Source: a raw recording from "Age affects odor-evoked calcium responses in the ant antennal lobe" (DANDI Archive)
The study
The authors image odour-evoked calcium in the antennal lobe of living clonal raider ants (Ooceraea biroi), asking whether odour coding differs between two-week-old, nurse-like workers and two-month-old, forager-like workers. Ants received five general odorants or two alarm pheromones, at 3% or 48% in paraffin oil, or the solvent.

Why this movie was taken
It is one trial of that collection, not chosen for what it shows: a 61-day-old line B worker given 48% ethanol, triggered from 2.4 to 7.4 s. GCaMP6s (ie1-DsRed, ObirOrco-QF2, 15xQUAS-GCaMP6s) reports calcium in Orco-positive olfactory sensory axons in the glomeruli. Right lobe, two-photon; up lateral, right anterior. Top row: mean of 4 planes 25-70 µm deep; bottom: 4 planes 85-130 µm; other depths are missed. Left: fluorescence, contrast set per row. Right: dF/F against the first 3 volumes (dark grey none, brighter rise, black fall). 40 volumes, 1.21 s apart, 0 to 47.18 s; 0.385 µm per pixel. Aligned in x and y only: depth motion can give flicker or bright and dark mottling, and bleaching slow dimming.

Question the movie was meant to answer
Does fluorescence in the lobe change around the ethanol stimulus and, if so, where, when and for how long, as distinct from motion or bleaching?

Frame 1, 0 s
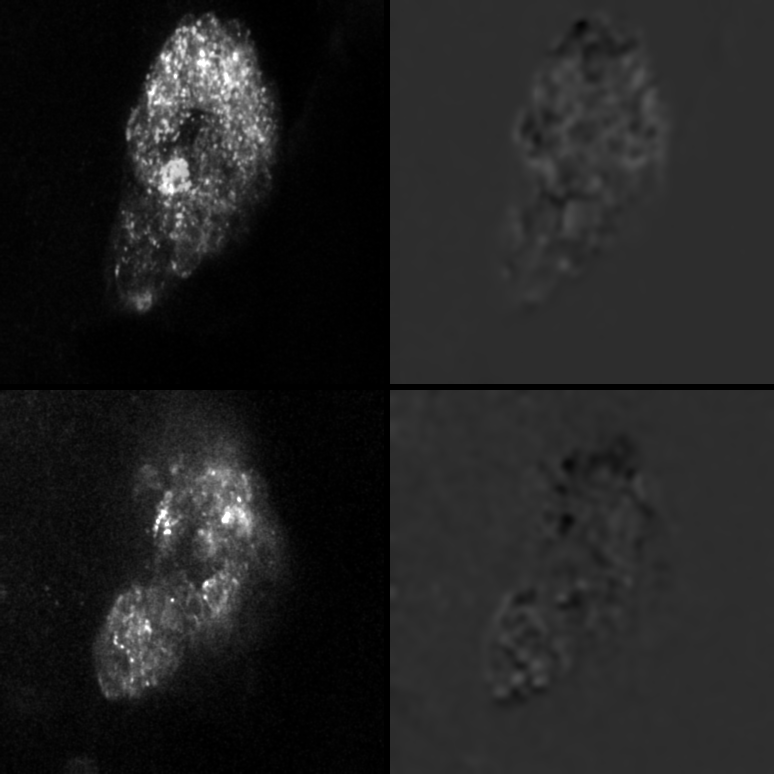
The antennal lobe is the ant's first olfactory relay, and here it is at rest before ethanol arrives. Sensory neurons in the antenna send axons into the lobe, where axons sharing a receptor type generally converge on one glomerulus and synapse onto projection neurons and local interneurons. When an odorant opens Or/Orco channels, spikes reach the terminals, calcium enters, transmitter is released and GCaMP6s brightens. The driver targets these Orco-positive axons, so within the lobe the movie reports input, not output. Ethanol will test which glomeruli, if any, this forager-aged worker recruits.

Resting GCaMP6s already outlines the neuropil. In the shallower planes, densely punctate terminals surround a dim core, probably fibres or neuropil poor in labelled axons, and one compact bright glomerulus-like cluster lies posteromedial to it. The deeper planes show a rounded medial-posterior lobe and a patchier lateral-anterior group. High resting brightness may reflect axon density or sensor level as much as calcium.

No glomerulus-sized rise stands out in dF/F. Fine light and dark mottling, with darker patches at the lateral edge at both depths, fits slight depth movement within the baseline, which includes this volume. That mottling sets the noise a real response must exceed.

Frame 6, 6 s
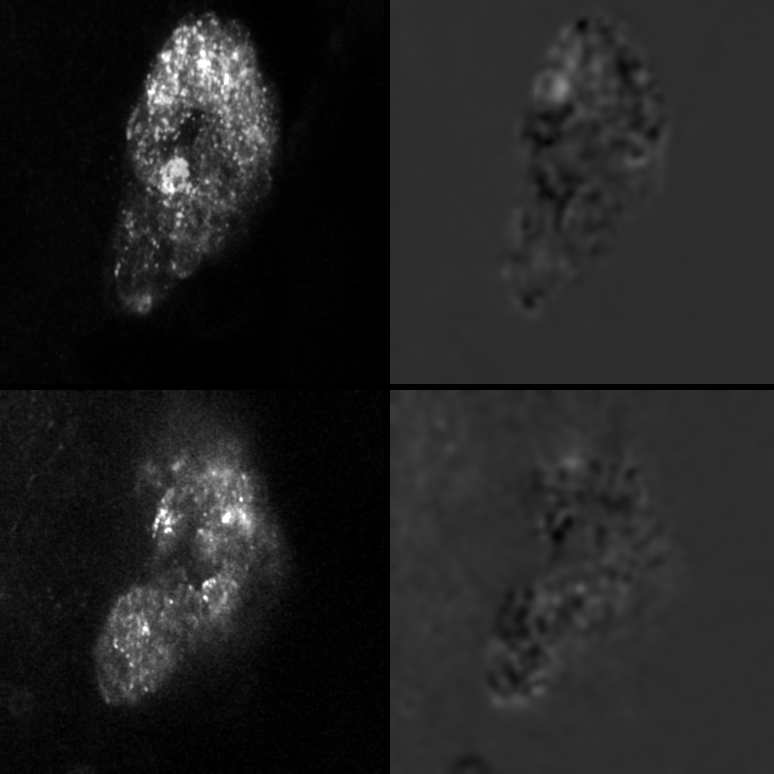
Labelled neurons probably begin to respond around the stimulus, both inside the lobe and beside it. In the shallower planes, a compact, rounded patch of Orco-positive axons on the posterolateral shoulder of the lobe brightens faintly at about 5 s (roughly 10%) and clearly by 6 s (roughly 30%), when a matching cluster also stands out in raw fluorescence. Its glomerulus-like size and growth over two volumes fit calcium entering terminals that share a receptor. The lag of 2-3 s after the trigger could combine odour travel, slow GCaMP6s rise and volume sampling.

In the deeper planes, fine labelled fibres some 40 µm posterior to the lobe's lateral end brighten abruptly at 5 s, with a slight glow around them, and stay bright at 6 s. The brain hardly shifts sideways, so calcium entry is likelier than displacement, though depth motion is not excluded. They lie outside the glomeruli and the movie does not show which cells they belong to.

The rest of the lobe shows no coordinated recruitment, and the bright posteromedial cluster does not rise. A small deep posterolateral spot appears at 4 s, is lost at 5 s and is faint at 6 s, so it cannot yet be told from motion. Dark patches in the deep medial-posterior lobe, strongest at 5 s with a bright medial rim, and a paired dark-bright medial tip above, suggest tissue displacement rather than inhibition.

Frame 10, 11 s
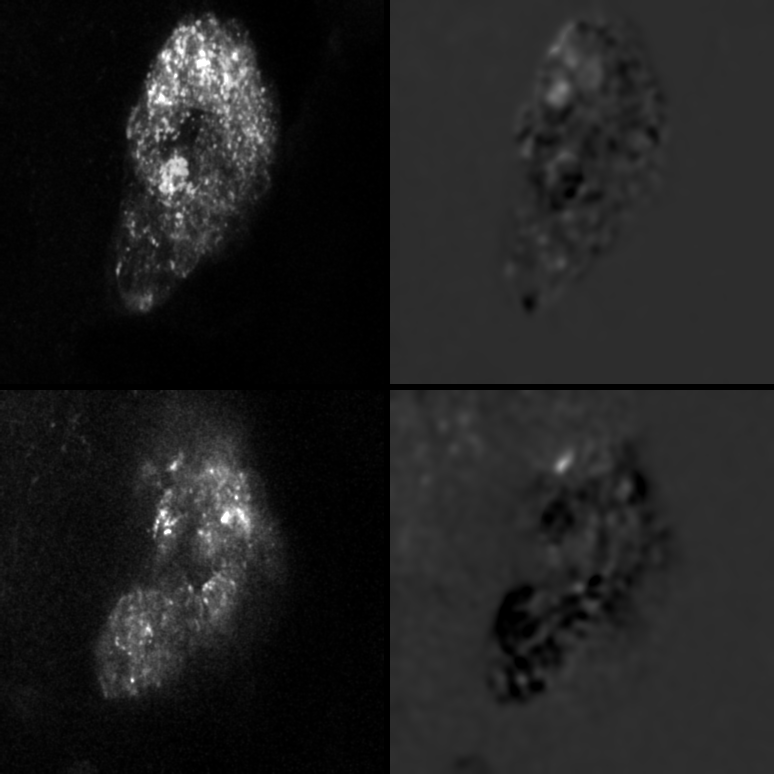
Ethanol exposure now coincides with activity in a restricted set of Orco-positive axons and in fibres outside the lobe. The shallower posterolateral patch holds about 35% above baseline at 7-8 s and still 25% at 11 s, and two fainter neighbours, lateral and anterior to it, join it by 7-8 s at about half that size. Such spread suggests two or three neighbouring glomeruli rather than one.

The fibres posterolateral to the lobe peak at 8-10 s, about half again as bright as at rest, and begin to dim by 11 s. Their steady course does not follow the volume-to-volume flicker of the neuropil, and the same fibres brighten in the same volume in two other trials of this ant, one with ethanol and one with isopropanol. Calcium entry tied to stimulus delivery is therefore likely, but not selectivity for ethanol; without a solvent trial, airflow could also drive it.

In the deeper planes, a compact posterolateral cluster rises sharply at 7 s, peaks near 8 s, just after the trigger ends, then dims and narrows by 11 s without reaching baseline. That timing fits calcium entry and slow GCaMP6s decay, but its weak flickering earlier means depth motion may contribute. The bright posteromedial cluster shows no rise. The deep medial-posterior lobe darkens abruptly at 11 s, with sharp dark edges and a changed outline, which fits depth displacement better than inhibition.

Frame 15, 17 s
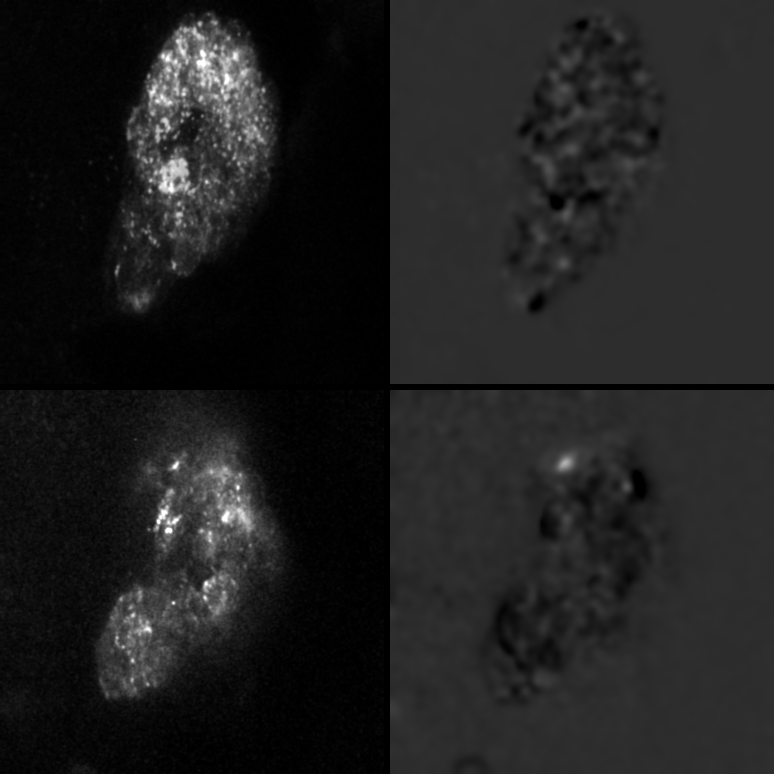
The responding terminals have probably returned to rest. The shallower posterolateral patch falls from about 30% above baseline at 12 s to 20% at 13-15 s, is only faint by 16 s, and by 17 s is lost in the mottling; its fainter neighbours fade a little sooner. A decline over several seconds after the trigger ends fits falling calcium plus slow GCaMP6s decay, making this the more credible ethanol response within the lobe. The fibres posterolateral to the lobe decline smoothly over the same seconds and are at baseline by 17 s.

The deep posterolateral cluster behaves differently. It vanishes at 12 s, partly returns at 13 s, vanishes at 15 s, then brightens again by 17 s, almost 10 s after the trigger closed. Such switching between volumes is more easily explained by a bright structure moving in and out of the sampled depths than by calcium decay, though a calcium rise at 7-8 s could still lie beneath the flicker and renewed activity cannot be excluded.

The deep medial-posterior lobe also darkens and partly recovers irregularly, supporting movement rather than sustained inhibition. The bright posteromedial cluster still shows no clear rise.

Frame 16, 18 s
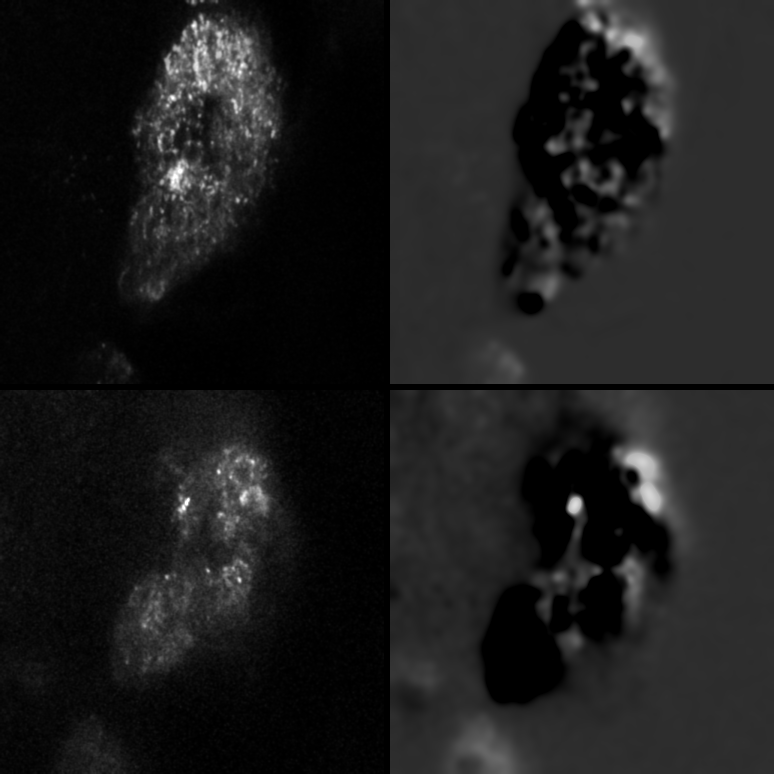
The ant's brain has moved abruptly. This is not a second wave of olfactory activity or widespread inhibition. Within one volume the deep neuropil is carried about 6-7 µm both anteriorly and laterally as a unit, while the shallower planes are displaced in the same direction by smaller, uneven amounts. Terminals in the shallower planes smear into short streaks, and a faint labelled structure, unidentified, appears medial to the lobe at both depths. Body or head muscle contraction, or a pulse of haemolymph pressure, could have caused this, but the movie cannot tell which. Coming about 11 s after the trigger closed, it is probably not a direct ethanol effect.

The dF/F extremes follow from displacement. The deep medial-posterior lobe goes black where it used to lie, and the bright anterolateral rim marks tissue moving into formerly dim space. The compact deep bright spot coincides with shifted, already bright terminals. The neuropil is also dimmer and its texture altered, so depth has probably changed too. The deep posterolateral cluster disappears, but calcium there cannot be judged in this volume.

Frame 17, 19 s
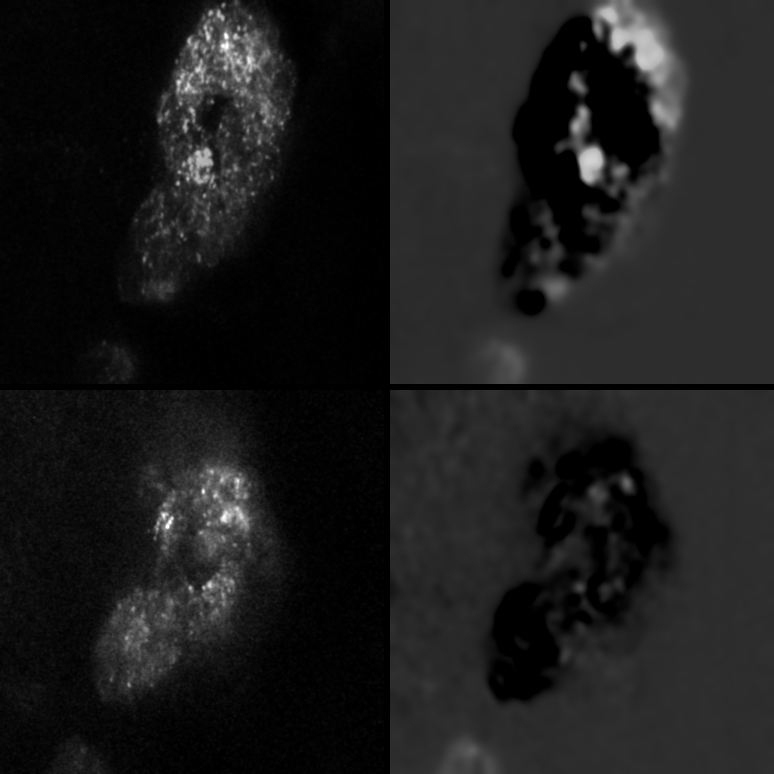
The brain is still moving, and its shallow and deep levels no longer move together. The shallow lobe, medial tip included, is now displaced nearly as one piece, almost 10 µm anteriorly and 4-6 µm laterally from rest. The deep neuropil has swung back posteriorly and medially to its resting position. Because planes are scanned at different moments within a volume, this could be one fast movement caught at different phases, or real bending of the tissue. The alignment may also exaggerate the opposition.

No new Orco-axon response is evident. The bright shallow dF/F spot is the posteromedial cluster, already bright at rest, now displaced, and the anterolateral rim is labelled neuropil over formerly dim space. The deep anterior extremes largely vanish as that tissue returns, confirming displacement. A dim core newly seen in the deep planes, with the medial structure still visible, suggests depth remains altered. The deep medial-posterior lobe is still dark, which cannot yet be read as inhibition.

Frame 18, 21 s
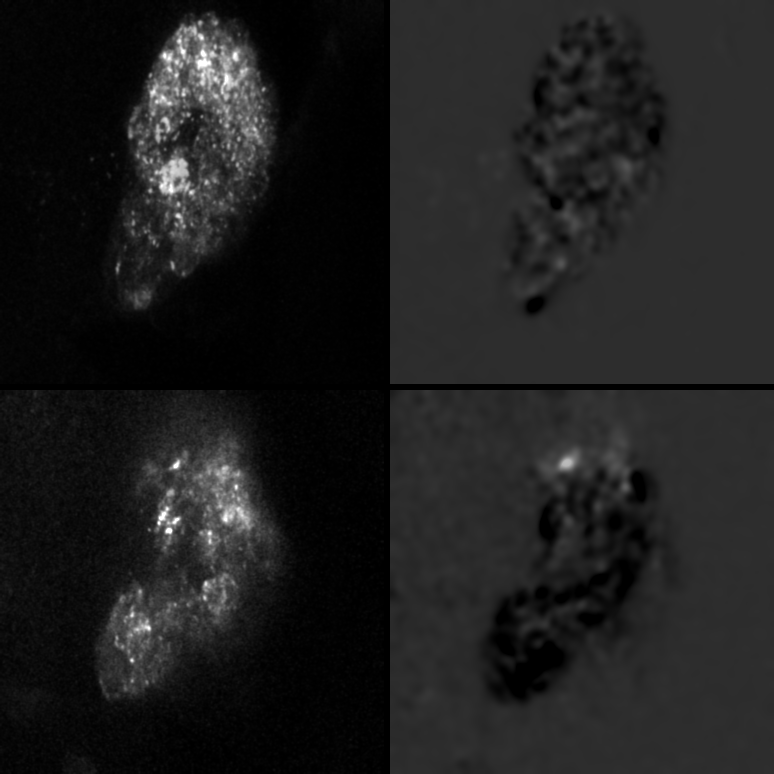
The brain has largely settled back, so the upheaval at 18-19 s was a brief, mostly reversible movement, consistent with a single muscle contraction or pressure pulse. Within about one volume the shallow lobe returns posteriorly and medially, its dim core and bright posteromedial cluster regain their positions, and the medial structure leaves the shallow planes. Shallow dF/F collapses to mottling, with a dark spot at the medial tip. The shallow extremes were therefore displacement, and no sustained Orco-axon response remains there.

The deep tissue has not fully recovered. Its medial-posterior lobe and a band running anteriorly from it remain dark, while raw texture shows different puncta and outlines, so a residual depth offset is more likely than inhibition. A compact cluster brightens again posterolaterally, at or near the earlier deep one. Its return as the tissue resettles, 13 s after the trigger, strengthens the case for depth movement, although spontaneous activity remains possible.

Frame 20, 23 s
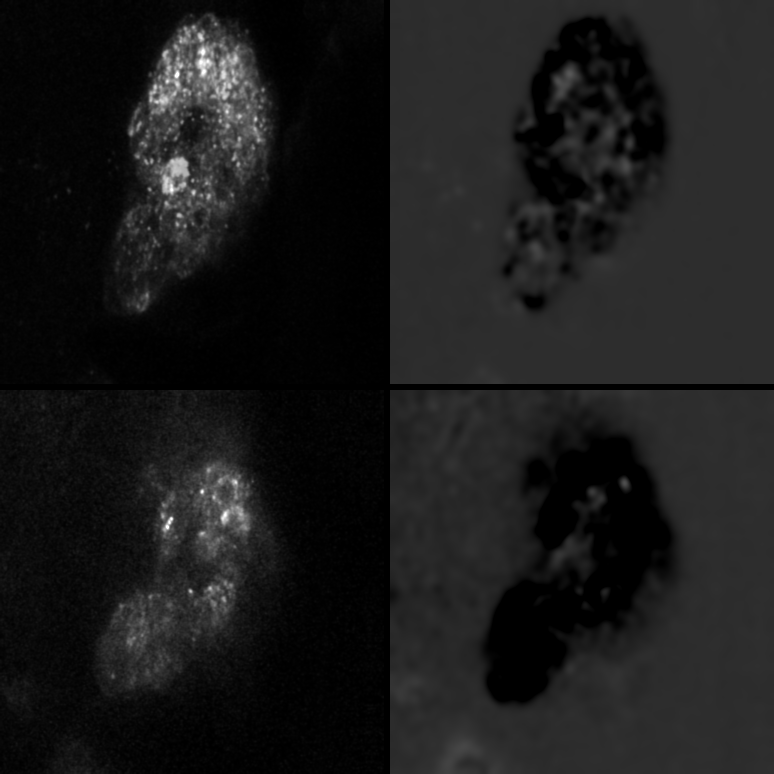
The brain moves again, this time mostly in depth, so the lobe-wide darkening is not convincing evidence that Orco-positive axons have fallen silent. At 22 s little changes except that the deep posterolateral cluster fades. By 23 s that cluster is gone, almost the entire deep neuropil has darkened, and so has much of the shallow lobe's margin.

The lobe barely shifts sideways, but its texture changes. The deep lateral-anterior group shows new ring-like outlines, the medial-posterior lobe looks smoother and dimmer, and the shallow medial-posterior part becomes a more continuous oval resembling the deep lobe. The tissue has therefore probably risen relative to the focal planes, exposing deeper neuropil at both levels. Bleaching would be gradual, and falling calcium alone should not redraw these outlines, though some real decrease could be hidden.

The movement at 18-19 s was therefore not an isolated event, as I suggested at 21 s. No new odour response is evident.

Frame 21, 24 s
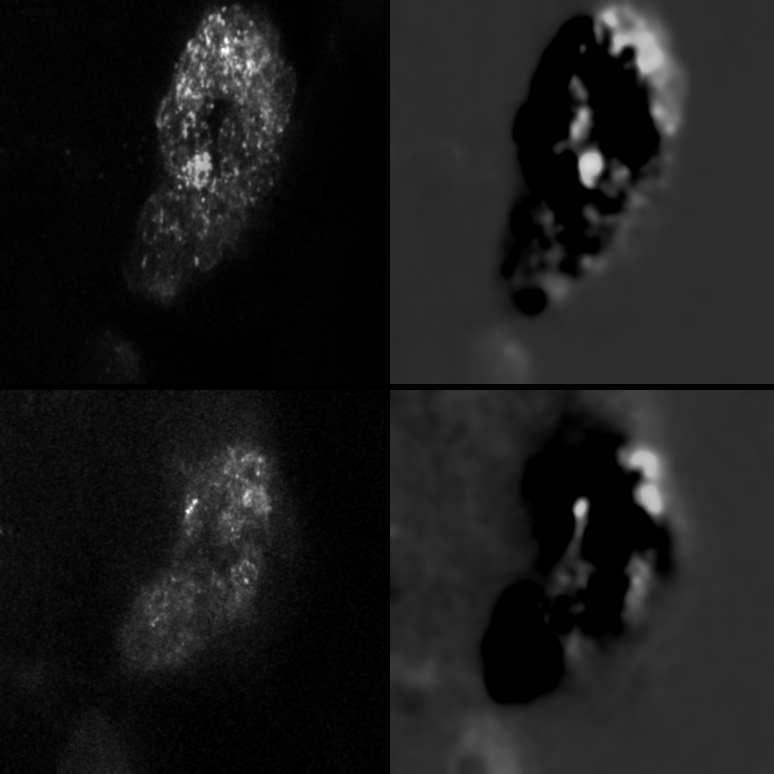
The brain swings anteriorly and laterally again, about 6 s after the first lurch, so the ant is probably making repeated movements, such as muscle contractions or pressure pulses. The depth shift at 23 s may have been the opening phase of this one. Unlike at 19 s, shallow and deep neuropil now travel together: the posteromedial cluster, the small bright deep spot and a deep ring-like glomerular outline all shift anteriorly by a similar distance, with a larger lateral shift at depth.

The strongest dF/F signals follow this displacement. The bright anterolateral rims are labelled axons over formerly dim space, and the two compact bright spots are structures already bright at 23 s. The medial-posterior lobe blackens its old site while its axons remain visible nearby. The unidentified medial structure becomes clearer at both depths, as at 18 s, and altered shallow texture suggests depth remains offset. No new odour response can be recognised 17 s after the trigger closed, though a weak one could be hidden.

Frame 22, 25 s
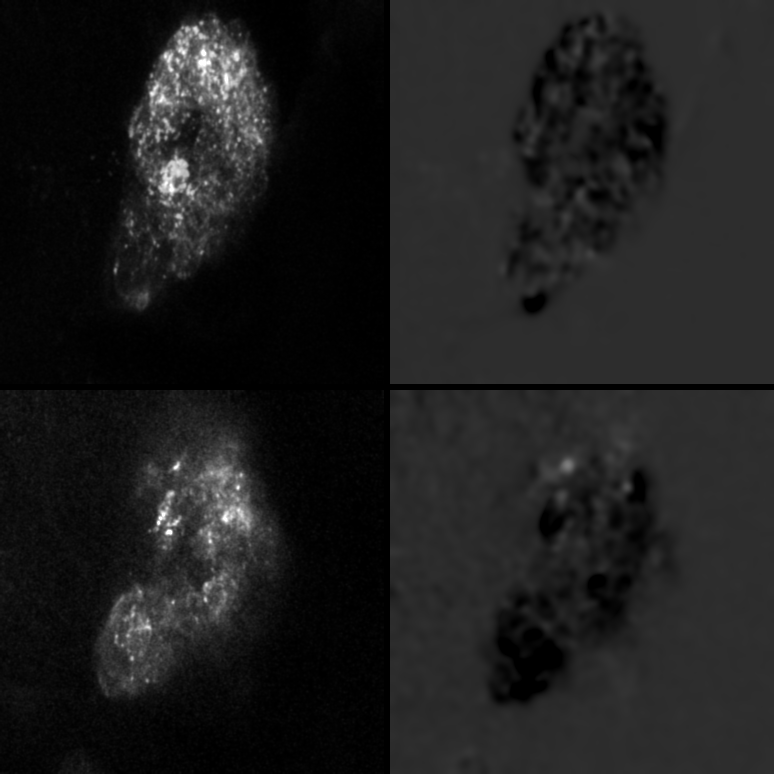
The brain springs back, so the second swing, like the first, is a brief, mostly reversible movement rather than a lasting change in Orco-axon activity. Within about one volume the shallow lobe returns posteriorly and medially, the posteromedial cluster loses its apparent dF/F rise while staying bright in raw fluorescence, and the unidentified medial structure leaves the shallow planes. Much of the deep neuropil also regains its brightness and punctate texture, which supports a depth shift as the main cause of the darkening at 23 s.

Recovery is incomplete. The medial tip and the deep medial-posterior lobe stay dark in patches, although labelled axons remain plainly visible there, so a residual depth offset is likelier than inhibition. Mild darkening across the shallow lobe could include some bleaching.

The deep posterolateral cluster reappears weakly, again as the tissue resettles, as at 21 s. This repeat further favours movement over renewed ethanol-evoked calcium, and no sustained odour response is evident 18 s after the trigger closed.

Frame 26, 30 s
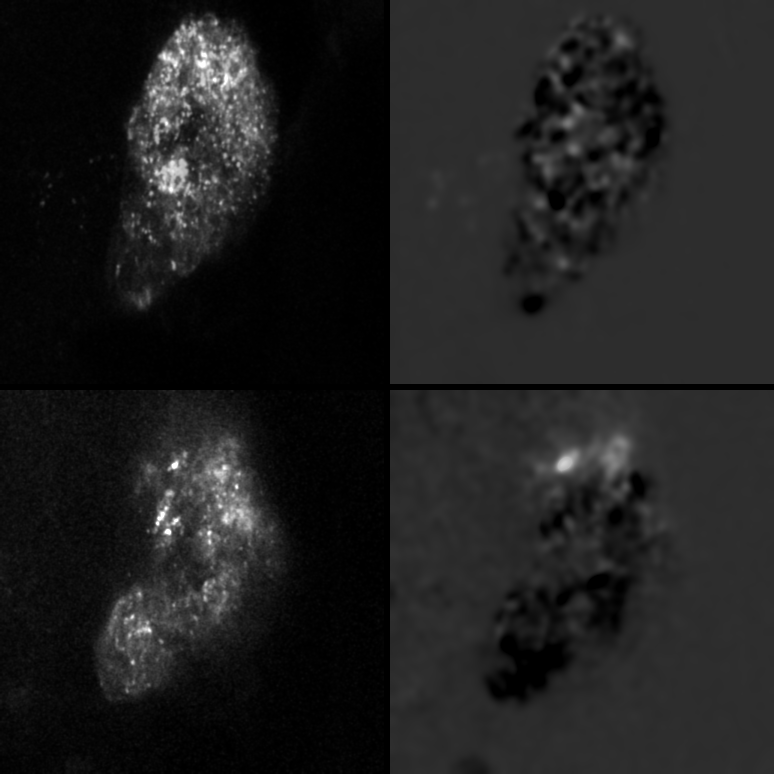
The brain is now comparatively still, but it has probably settled at a slightly different depth rather than entered a new odour response. The deep posterolateral cluster brightens again by 27 s, reaches a plateau at 28 s and then creeps up slightly to 30 s, over 20 s after the trigger closed, while a broader patch just anterior to it, at the lateral edge, grows more gradually. The lobe hardly shifts sideways, so in-plane displacement cannot explain these rises. Slow depth drift can: over the same seconds the shallow mottling coarsens, a persistent dark spot forms beside the posteromedial cluster, and faint puncta appear posterior to the lobe.

The fibres posterolateral to the lobe, which brightened with the stimulus, stay slightly below baseline while the cluster brightens, and the shallower posterolateral response does not clearly return. Neither of the more credible stimulus signals therefore accompanies this late rise. Spontaneous or delayed calcium entry into the deep cluster alone remains possible.

The deep medial-posterior lobe stays dark while its axons remain visible, again favouring a depth offset, perhaps with some bleaching.

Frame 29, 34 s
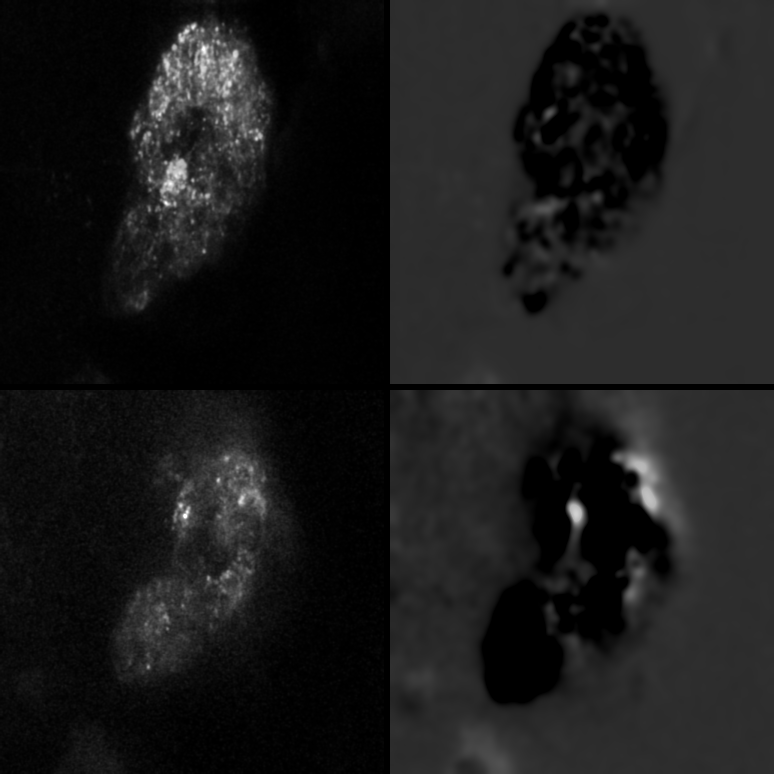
The brain lurches a third time, after a quiet stretch in which Orco-axon activity gave no sign of a new odour response. From 30 to 33 s the deep posterolateral cluster and the patch anterior to it stay bright with only small fluctuations. A plateau without decay, more than 20 s after the trigger closed, fits a static depth offset better than ethanol-evoked calcium, though tonic activity is possible.

By 34 s the whole deep neuropil has shifted about 7 µm anteriorly and 4-5 µm laterally, in the same direction as the earlier lurches. The medial-posterior lobe blackens its former site while its axons remain visible nearby; the bright anterolateral rim and compact spot coincide with displaced labelled axons. The shallow lobe moves little sideways but darkens widely, its lateral terminals streaking and its dim core widening, so depth has probably changed too. The unidentified medial structure reappears at both depths, as in earlier lurches.

Intervals of about 6 and then 10 s suggest intermittent body or head movements. The deep cluster's disappearance cannot be read as calcium decay.

